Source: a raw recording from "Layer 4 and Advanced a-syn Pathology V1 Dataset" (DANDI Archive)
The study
Alpha-synuclein preformed fibrils, which seed Lewy-like aggregates, were injected into mouse primary visual cortex (V1). Neuronal calcium was imaged there in vivo to follow layer 4 activity 3-6 months after injection and, in a different mouse line, activity at an advanced stage of pathology.

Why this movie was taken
It is one of many runs, spontaneous or with visual stimulation, across mice and months. This is a spontaneous run in live Scnn1a-Cre:GCaMP8s mouse 1271, 5 months after injection; the file does not say whether it received fibrils or was a control. GCaMP8s, mainly in layer 4 excitatory neurons, brightens when they fire; it does not label aggregates. Left: two-photon fluorescence, fixed contrast. Right: dF/F in the same field, against each pixel's 30th percentile in this clip, black 0% to white +94%; fine speckle is noise and embossed edges are tissue motion. Raw imaging was 10 Hz; four raw frames are averaged per movie frame (0.4 s), giving 150 frames over 0-59.6 s, an excerpt (raw frames 924-1523 of 3000). Frames were rigidly aligned (largest shift 4 px) and smoothed; bleaching was not corrected. Scale is not recorded; the picture may be rotated or mirrored. It was not chosen for its content and may be uneventful.

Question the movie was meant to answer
What spontaneous calcium activity, if any, do the labelled V1 neurons show during this minute, where and when, and is any of it shared between cells?

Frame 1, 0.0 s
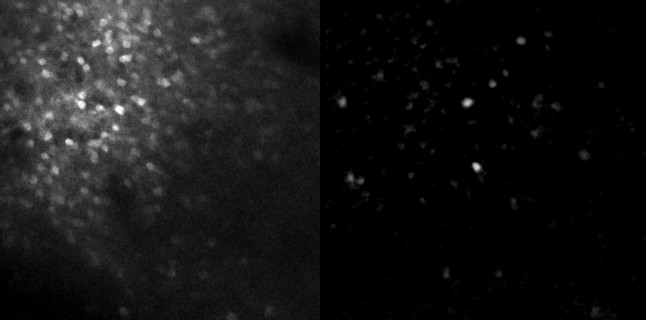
These are excitatory neurons of mouse primary visual cortex, mostly layer 4 cells, which normally receive visual thalamic input, excite one another through local synapses and pass activity on to layer 2/3. When one fires, calcium enters through voltage-gated channels and GCaMP8s brightens, then dims over a few hundred milliseconds or more as calcium is cleared, so each 0.4 s frame sums recent spikes rather than resolving them. With no stimulus presented, this minute probes the circuit's own activity. In other work, alpha-synuclein aggregates have disturbed synapses and excitability, but this animal's treatment is unknown and aggregates are unlabelled.

The labelled somata crowd into one side of the field and thin out elsewhere, which may reflect uneven expression or tissue tilting through the focal plane; the dark gaps among them are probably vessels. At this moment the population is sparsely active: two well-separated somata at the edge of the dense patch stand far above their own baselines, and perhaps a dozen others, including a close pair, are modestly raised. Many of the brightest cells show little dF/F, so their brightness probably reflects indicator level or resting calcium rather than current firing. One frame cannot show whether the coactive cells share input.

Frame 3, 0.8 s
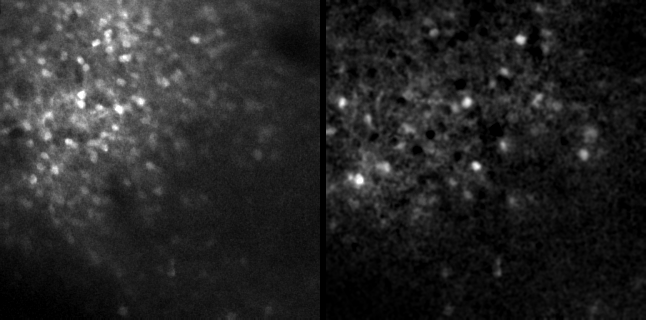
The local network has moved from scattered firing toward a weak, shared rise. Over 0.8 s the felt of dendrites and axons between somata brightens by roughly a fifth across the dense patch, and the diffuse signal of the sparsely labelled side gains nearly the same proportion; dF/F damps dim tissue and understates it there. Neuropil GCaMP8s pools calcium from many processes, plus some out-of-focus cells, so this probably reflects many inputs becoming active together, from recurrent layer 4 or thalamus-driven firing. In other V1 recordings neuropil modulation was coherent over at least 200 µm (PMC5519560), so a field-wide rise is plausible.

Somatic recruitment is selective. One member of the close pair climbs sharply between 0.4 and 0.8 s, a neighbour joins it, and two cells out in the sparse region also rise, so the coactivity is not confined to one cluster. The two cells active at the start remain raised, which suggests continued spiking, though slow calcium clearance may contribute. Soma-sized dark spots, many on labelled cells, stay near baseline, and the brightest somata gain less than half as much as the tissue around them. That argues against a uniform brightness change, though slight axial movement could contribute.

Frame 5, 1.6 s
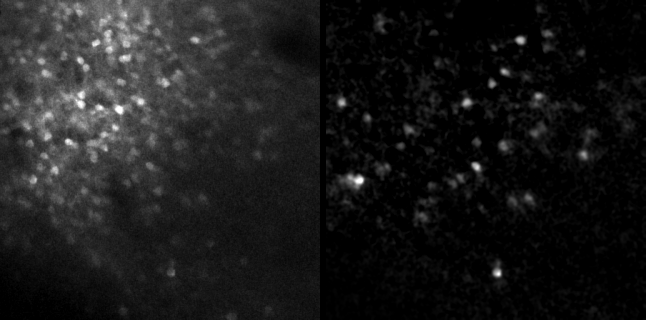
The shared rise subsides while a selected set of neurons stays active. Between 0.8 and 1.6 s the neuropil across the dense patch falls in two steps to about its own baseline, so the common drive probably ended within about a second. Most of the strongly raised somata, including the bright close pair, dim only modestly. Fine processes generally clear calcium faster than cell bodies, so this lag could be slow somatic decay, continued spiking, or both.

Recruitment has not stopped, though. A soma isolated in the sparse region jumps at 1.2 s and stays high, two adjacent cells beyond the patch edge brighten together, and another at the edge climbs more gradually. These cells rise as the neuropil falls, so they are not simply following its signal and probably receive their own inputs or respond late. Axial movement could contribute to the general dimming, but not easily to these opposite, cell-specific changes.

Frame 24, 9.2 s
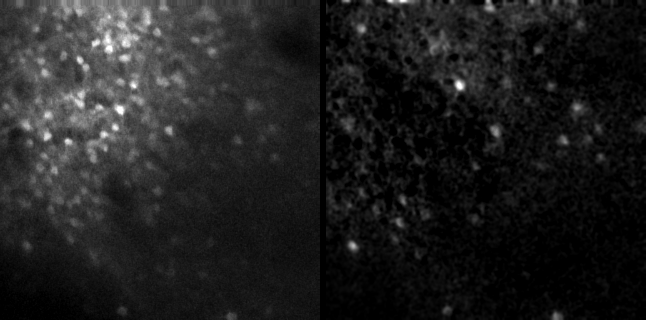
The first group falls quiet, then a largely different set of cells becomes active. The close pair fades over about 2.4 s and is near baseline by 5.6 s. One neuron at the patch edge instead dims to about a third of its peak by 5.2 s and returns almost to full by 6.0 s, so it probably fired again rather than clearing one burst. The isolated cell in the sparse region also brightens again, at 4.0 s and at 6.8 s, so it has three separate active episodes.

From 6.8 to 8.0 s, dispersed cells in the sparse region and faint field-wide neuropil rise together. One lower-patch soma fires strongly from 7.2 s, within a frame of that rise, and several others join it by 8.0 s. This suggests a second, weak episode of shared input. Neuropil falls back at 8.8 s and lifts again at 9.2 s with different cells, including a strongly active upper-patch neuron. The image is slightly blurred at 6.8, 8.0 and 9.2 s, so the tissue may have shifted a little in depth, but many soma-shaped holes at 9.2 s lie on quiet labelled cells within raised neuropil and need not be movement. The brightest new cells are therefore probably firing, while the faint ones remain uncertain. Animal movement could cause both tissue shift and V1 activation, but behaviour is not shown.

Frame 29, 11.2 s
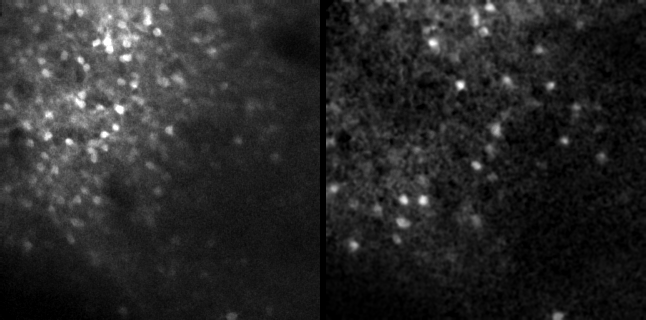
A new, more synchronous group of neurons is now firing, and the local network rises together with it. Two neighbouring somata in the lower patch and another at its edge brighten from 10.4 s and climb sharply by 10.8 s. A cell in the sparse region joins at 10.8 s but dims by 11.2 s, while the lower pair stays high. The pair's matched timing suggests common input or mutual excitation, though 0.4 s sampling cannot separate these. One of the two also fired strongly near 7.6 s with little response from the other, so they are not tightly bound to each other.

Neuropil around the pair steps up at 10.4 s, in the same frame as their first rise, holds at 10.8 s and steps up again at 11.2 s, more widely, as several upper-patch somata rise. As in the first shared episode, neither the cells nor the neuropil visibly lead. The slight blur at 10.4 s largely clears by 10.8 s, so the tissue has probably returned near its usual plane. That could inflate part of the neuropil step and explain one patch cell's dip near 10.4 s and recovery, but less easily the selective rise of the pair.

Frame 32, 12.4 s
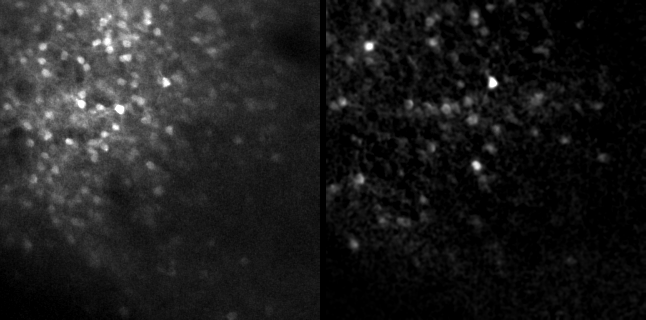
The shared rise peaks and ends within about a second, while a few neurons start or continue firing on their own schedule. Neuropil spreads into the upper patch by 11.6 s, then falls at 12.0 s and further at 12.4 s. Its continued rise after the tissue had settled strengthens the case for real network input. The synchronous lower pair fades together from 11.2 s to near baseline, as expected if both cells fired one brief burst and then cleared their calcium.

Other cells diverge from this decay. A soma in the upper patch switches on at 11.6 s, at the neuropil peak, and doubles its signal at 12.0 s as the neuropil falls, while one at the patch edge climbs from 11.6 to 12.4 s as a nearby neuron fades. Another edge cell brightens steadily through the fall, suggesting continued or renewed spiking. These cells join at the shared peak and then outlast it. The row of faint somata at 12.4 s lies in a band crossing the field, with embossed edges, so brief movement during scanning probably contributes, and some of the final neuropil drop may be movement too.

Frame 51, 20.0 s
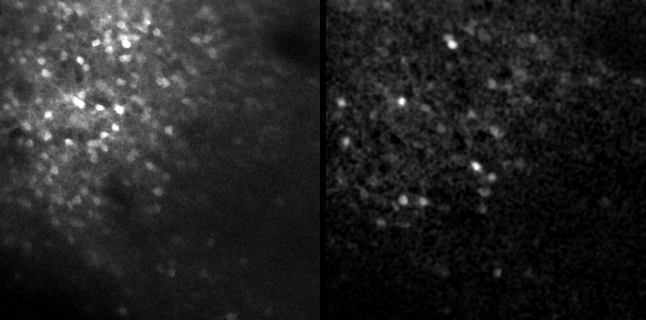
Firing narrows to a few persistently active neurons while the network is quiet, then passes to new cells during two faint shared rises. Neuropil is near baseline for most of 14.8 to 17.2 s, yet two neurons at the patch edge stay strongly raised. One starts to fade at 18.0 s and has lost more than half its signal by 20.0 s, while the other remains high throughout. Calcium from one burst would have cleared, so both probably kept spiking, each stopping on its own schedule.

In the lower patch, the two neighbours that fired in step at 10.4-12.0 s now fire apart: one switches on by 14.8 s, the other only at 17.6-18.0 s. Their earlier synchrony therefore probably reflected shared input at that moment rather than fixed coupling. Neuropil lifts across the field at 17.6-18.4 s, subsides by 19.2 s and lifts again at 19.6-20.0 s. Two touching upper-patch somata fire together at the first peak, at 18.0 s, and a central cell brightens in the same frame and stays up to 20.0 s, so these cells join the shared rise rather than precede it. The texture at 17.6 s is mostly movement, but the rise outlasts that frame.

The band of faint somata persists at 13.6 s and partly to 16.0 s, so one brief movement does not explain it; some cells may have been firing.

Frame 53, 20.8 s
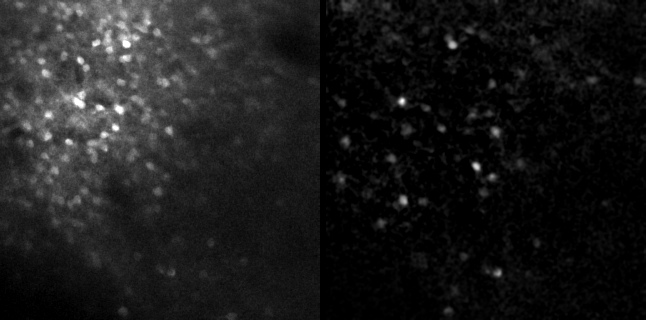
The faint shared rise ends about a second after it began, leaving a mosaic of active neurons. Neuropil, up since 19.6 s, is still raised at 20.4 s but is near baseline across the field by 20.8 s. The common drive was therefore brief and weak; the streaked texture at 20.4 s also shows slight tissue movement, which may add to so abrupt a fall.

Individual cells again go their own ways. The central neuron and the persistent edge neuron stay strongly raised, so both probably keep spiking. The two touching upper-patch somata dim together, while the lower-patch neighbours separate: one stays bright as the other fades. Another edge cell and a small patch soma climb by 20.4 s and remain raised after the neuropil falls. In the sparse region, one cell brightens progressively and a second appears. As in earlier episodes, somatic activity outlasts the shared signal, through late recruitment, continued spiking or slower calcium clearance.

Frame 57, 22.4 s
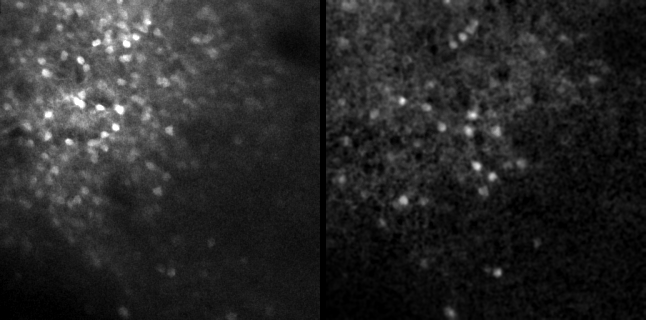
The network enters another shared rise, stronger than the one at 20.0 s, and cells in the upper patch are among the first to join. The touching pair there stays active while adjacent somata join at 21.2 and 21.6 s, forming a short row of active neurons. Neuropil around them lifts slightly at 21.2 s, in the same frame, then spreads by 22.0 s and covers most of the field by 22.4 s. The early cells may help recruit the network through recurrent synapses, or simply respond first to common input that reaches this region first.

As neuropil rises, edge neurons are recruited: one climbs steadily from 21.2 s, its neighbour jumps at 22.4 s, and another that had faded brightens again, so it probably fired anew. The central neuron and a lower-patch soma dim modestly as this spreads, whereas the persistent edge neuron remains high, so individual firing is not locked to the shared drive. Some soma-sized spots stay dark, which argues against uniform brightening, though slight depth movement could still add to the neuropil lift. A cell in the sparse region also brightens gradually.

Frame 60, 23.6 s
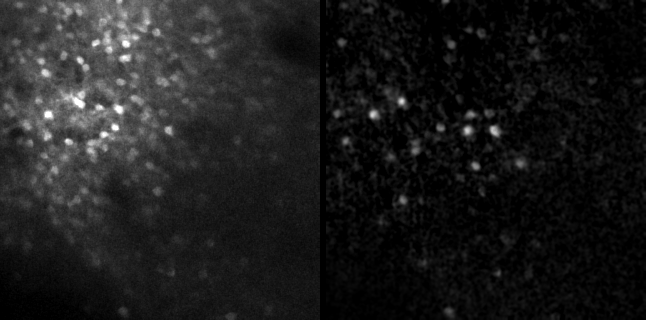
The shared rise collapses within about a second, leaving a small set of independently active neurons. Neuropil stays raised at 22.8 s, falls at 23.2 s and is near baseline across the patch by 23.6 s, so the common drive has probably ended. Tissue texture at 22.8 s and fine streaks at 23.6 s mean movement may exaggerate the fall.

Somata follow different courses. The upper-patch row that led the episode fades first, with two lower edge neurons and the sparse-region cell following. That suits brief firing followed by calcium clearance. In contrast, a soma inside the patch jumps at 23.2 s, just as the neuropil falls, and stays high beside a neighbour that was already active. Two adjacent edge neurons also remain strongly raised, one having brightened further at 22.8 s, and a fainter close pair emerges in the patch at 23.6 s. Such opposite changes are hard to explain by movement alone; they favour cell-specific late input or continued spiking, as after earlier episodes.

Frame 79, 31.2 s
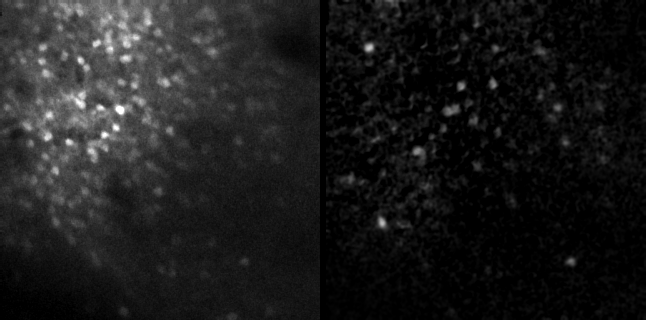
Small groups of neurons stay active between brief shared pulses, and a later pulse brings a change of active cells. By 24.8 s two edge somata have brightened beside the pair already active there. This four-cell group still fires at 24.8-25.2 s while neuropil is near baseline, so local coupling or shared input may hold it. One member stays high through 28.8 s, so it probably kept spiking, while the others fade.

Neuropil then lifts in short pulses at 25.6, 27.2 and 28.4 s, each fading within 0.8 s or less. A lower-patch soma peaks in the same frame as the 25.6 s pulse, so it follows or shares that drive rather than anticipating the next one. Two patch somata already raised by 24.8 s strengthen through these pulses and are still bright at 28.8 s. By then an upper-patch cell, first raised with the 27.2 s pulse, is strongly active, again outlasting the shared signal.

A further lift at 29.2-29.6 s, clear on the sparse side too, coincides with a far upper-patch neuron and an isolated sparse-region cell lighting up as the earlier cells dim. Both remain raised at 31.2 s, when another lower-patch soma appears. Embossed texture at 30.0 and 31.2 s suggests slight tissue movement, making the patch's weaker changes uncertain, but the isolated cell's rise probably reflects firing.

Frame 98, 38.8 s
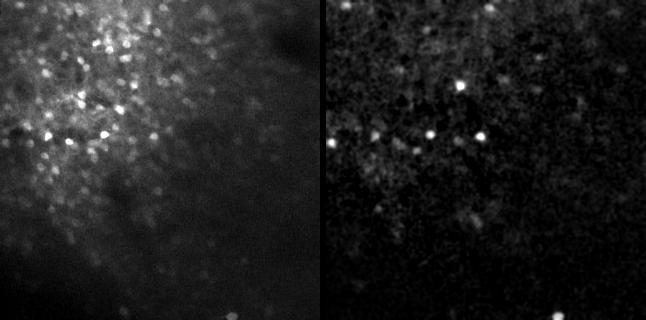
Activity passes from a brief, dispersed group to a few neurons that keep firing for seconds while the surrounding network is nearly silent. The far upper-patch neuron, the isolated sparse-region cell and the lower-patch soma seen at 31.2 s have largely faded by 32.4 s, when other somata and neuropil are raised, though streaked texture makes the neuropil change uncertain.

By 33.6 s two nearby patch somata and one further up are strongly raised. One of the nearby pair fades by 36.4 s, but the other two stay high to 38.8 s, too long for one burst, so they probably keep spiking. At the patch edge, one cell fades after 32.4 s as its neighbour climbs, peaks around 35.2 s and stays raised.

These cells stand out most at 36.4 s, when neuropil is at its quietest, so sustained firing does not need broad drive. At 37.2 s neuropil jumps by about a tenth across the field for a single frame, and a cell at the patch's far side, weakly active since 35.2 s, flares with it. Neuropil eases at once, then climbs again by 38.8 s, mainly in the upper patch, with new upper-patch somata while some soma-sized spots stay dark. Brief shared inputs thus come and go around cells that fire on regardless.

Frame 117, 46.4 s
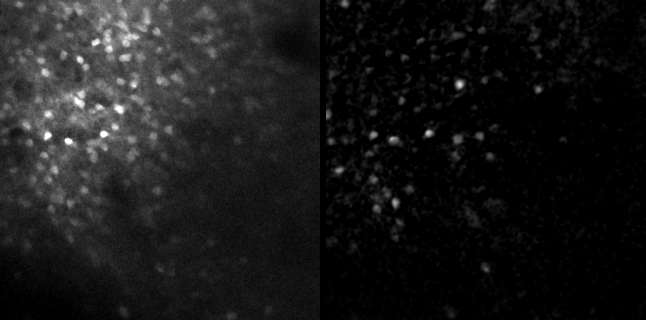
After a short quiet, the network enters the longest shared rise so far, centred on the lower patch. Neuropil falls across the field at 39.2 s and stays low through 40.0 s, then climbs by 40.8 s and remains raised for nearly five seconds, to 45.2 s. The upper patch eases after its first lift, while the middle and lower patch build to a peak near 44.4 s; the sparse side stays raised too. At 45.6 s the signal drops to about baseline everywhere in one 0.4 s step. The brightest somata change much less than the tissue around them at both ends, so a field-wide brightness change is unlikely to explain it.

Several lower-patch somata become active from 40.4-41.2 s, together with this rise, so shared input, recurrent excitation or both could sustain it. One upper neuron stays raised throughout, extending its probable sustained firing beyond 12 s. At the patch edge, one neuron fades gradually as its neighbour brightens by 41.2 s, then weakens by 44.0 s. A central neuron drops after 38.8 s and is bright again at 44.0 and 45.2 s, suggesting renewed spiking, although tissue distortion at 41.2 and 42.4 s makes its dip uncertain. A soma at the patch's far side climbs from 44.4 s and flares at 45.2 s. By 46.4 s several somata remain modestly raised and an isolated sparse-region cell appears; embossing in the upper patch makes its faint spots unreliable as evidence of firing.

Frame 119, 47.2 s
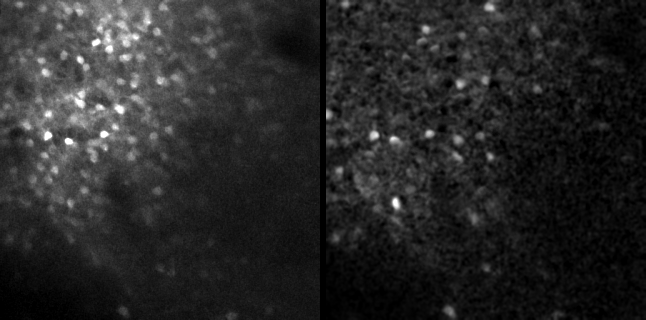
Another widespread rise begins within two seconds of the last one, as activity is redistributed among individual neurons. Neuropil near baseline at 46.4 s is raised across the patch by 47.2 s, most around the lower patch, so many local processes may be receiving input together. The diffuse signal of the sparse side gains almost as large a share, while the brightest somata gain only about half as much as the tissue around them, so a field-wide brightness change explains little of it. Streaked texture at 46.8 s shows some tissue movement.

The somata do not simply follow this lift. A lower-patch neuron dips at 46.8 s, then brightens strongly. Two neighbouring patch somata strengthen and upper-patch cells appear, while the brightest interior neuron dims modestly. In the sparse region, one cell peaks at 46.8 s and largely fades by 47.2 s, as expected after a brief burst, while another brightens progressively. These opposite changes favour cell-specific firing. Several patch somata were already raised before the neuropil, but they had been active since the long rise that ended at 45.6 s, so their lead does not show that they recruited the network.

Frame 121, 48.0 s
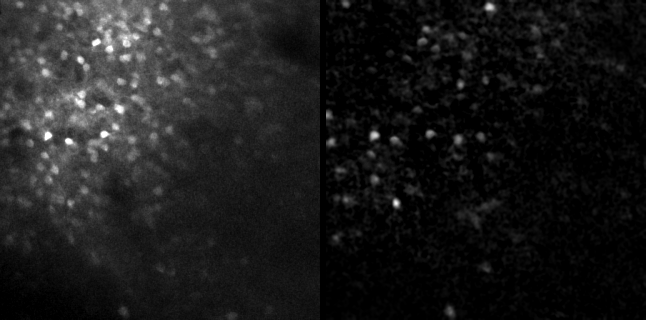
The shared rise ends abruptly, leaving a scattered set of active neurons. Neuropil is still raised at 47.6 s, now most clearly in the lower patch, then falls to about baseline everywhere by 48.0 s. The sparse side darkens in the same 0.4 s step, as it would if the shared signal spans the field, and the brightest somata lose only about half as much as the tissue around them. The fall therefore probably marks the end of shared input rather than a change in overall brightness. With jGCaMP8 indicators, transients in axons and dendrites are particularly rapid (PMC10060165), so the signal can vanish soon after the drive stops.

Somata again outlast the shared signal. The bright lower-patch neuron stays high, dimming only slightly by 48.0 s, and the sparse-region cell that had been brightening remains raised, so continued spiking or slow calcium clearance holds both up. Two neighbouring somata in the upper patch fade together, as expected after brief firing. Meanwhile, a cell at the field's margin appears at 47.6 s and another soma emerges within the lower-patch neuropil; both persist as the neuropil falls, which favours cell-specific firing. One interior neuron brightens at 47.6 s as its neighbour dips and then partly recovers, but dark rims around nearby somata suggest tissue movement, making that exchange uncertain.

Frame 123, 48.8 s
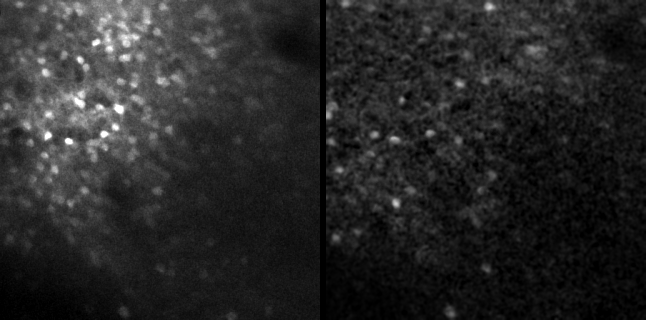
The local network rises again in a single step after less than a second of quiet, while most active neurons hold steady or fade. Neuropil stays near baseline at 48.4 s, then lifts by more than a tenth across the patch by 48.8 s, and the sparse side gains about as much. The brightest somata gain only about half as much as the tissue around them, and the image is equally sharp and aligned in both frames. Renewed shared input, reaching the whole field at once, is therefore likelier than movement or a brightness change, though neither can be fully excluded.

Somata offer only modest support for new recruitment. Two cells near the patch's lower flank and a diffuse spot at its upper far side emerge with the neuropil. A small soma inside the patch, which had also been active near 44.8 s, begins to brighten; the dark spot beside it is a bright, quiet neighbour, so this is probably firing rather than displacement. The bright lower-patch neuron and the sparse-region cells remain raised, suggesting continued spiking or slow clearance. In the row across the patch, one edge neuron and two interior cells fade over successive frames, while the edge neuron's neighbour stays high after brightening at 48.4 s.

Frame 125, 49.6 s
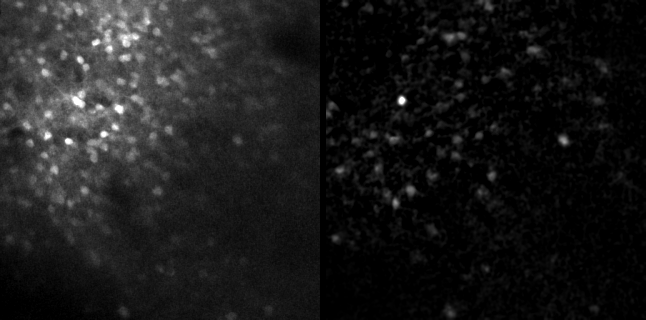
One neuron inside the patch now fires much more strongly than any other as the latest network lift dies away. Its soma, already brightening at 48.8 s, jumps at 49.2 s and is still at the top of the dF/F range at 49.6 s. That calls for a strong burst or continued spiking, with indicator saturation or slow clearance perhaps helping to hold it up. Its neighbours do not follow, and a bright labelled soma touching it stays at baseline, so one strongly active cell does not visibly recruit those around it.

Neuropil falls by 49.2 s and reaches baseline by 49.6 s, with the sparse side dimming in step, so the shared drive has probably ended across the field. Against this dimming, a previously quiet sparse-region cell brightens over two frames and a close upper-patch pair appears at 49.6 s, favouring cell-specific firing. The bright lower-patch neuron and the row across the patch fade, consistent with calcium clearance as spiking wanes.

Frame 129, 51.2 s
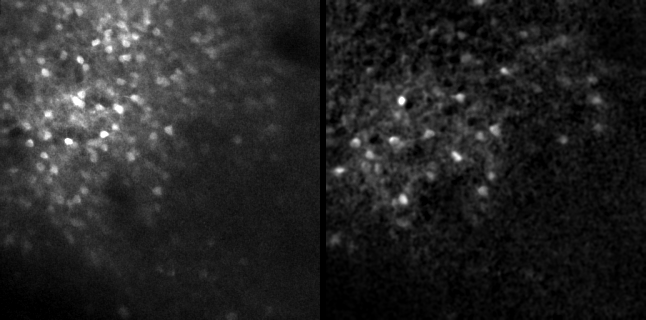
The network builds another shared rise, this time gradually and joined early by individual neurons. After neuropil reaches its lowest at 50.0 s, several mid- and lower-patch somata strengthen by 50.4 s, while neuropil is still faint. Neuropil then rises stepwise to 51.2 s, strongest in the middle of the patch, and the diffuse signal of the sparse side climbs alongside to a lesser degree. That gradual growth, steepest around the active cells, suits shared synaptic input.

Recruitment is staggered. One patch-edge neuron climbs through 51.2 s, and a lower-patch soma brightens at 50.8 s, while another lower cell peaks at 50.4 s and then dims. The bright sparse-region cell fades, as expected after firing wanes. The very bright interior soma stays at the top of the range for two seconds, which suggests sustained spiking; the dark spot beside it marks a labelled neighbour that stays quiet within the raised neuropil.

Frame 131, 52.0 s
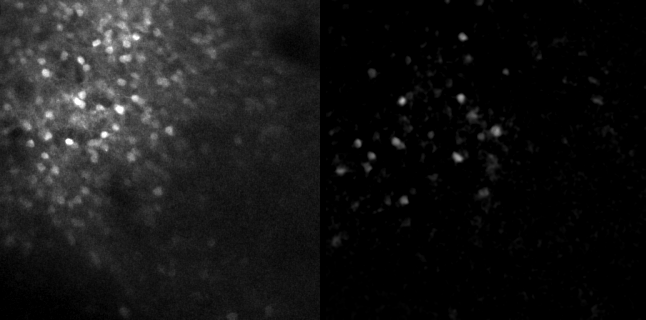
The gradual shared rise holds through 51.6 s, while active neurons continue to turn over. Neuropil then drops below its baseline everywhere by 52.0 s, barely labelled regions included. The shared signal has been just as widespread when it rises, and the brightest somata lose clearly less than the tissue around them, so the shared input probably stopped within about 0.4 s. A small change in overall brightness cannot be excluded.

An upper-patch neuron brightens further at 51.6 s and remains raised through the drop, as does one in the row across the patch that strengthened in the same frame, so both probably fired during the late shared rise. A fainter upper soma also emerges, while another row cell and several sparse-region cells fade, as expected after brief firing. The very bright interior neuron is still near the top of its range at 51.6 s and loses about a third of its signal by 52.0 s, suggesting that its sustained spiking stopped at about the time the shared input did. One lower-patch soma dips and then stands out again at 52.0 s, compatible with renewed spiking or a small tissue shift.

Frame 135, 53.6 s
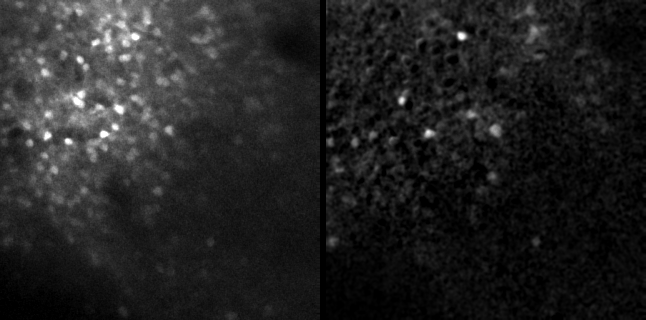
The network is nearly silent until 52.8 s, then a new shared lift coincides with firing in a few neurons. While neuropil stays below baseline, most somata fade as calcium clears. One lower-patch neuron instead strengthens at 52.4 s and remains raised at 52.8 s, so it probably fired without broad drive.

At 53.2 s the whole field lifts in one step, even where few cells are labelled. The image blurs slightly, with diagonal streaks and then soma-shaped holes in the upper patch, so the tissue moved a little and may exaggerate the step. Yet the brightest somata gain less than half as much as the tissue around them, so most of the lift is probably neuropil calcium.

Selective changes are clearer still. An interior neuron brightens at 53.2 s and further at 53.6 s, while an upper-patch neuron, active and then fading earlier, flares at 53.6 s, suggesting renewed spiking. Another patch neuron fades against the rising background, and one at the edge stays raised throughout. The interior neuron that dominated from 49 to 52 s also brightens again. If the animal moved, arousal could link movement and firing, but in other work locomotion drove V1 excitatory cells during visual stimulation and hardly at all in darkness (PMC5030095); behaviour is not shown here.

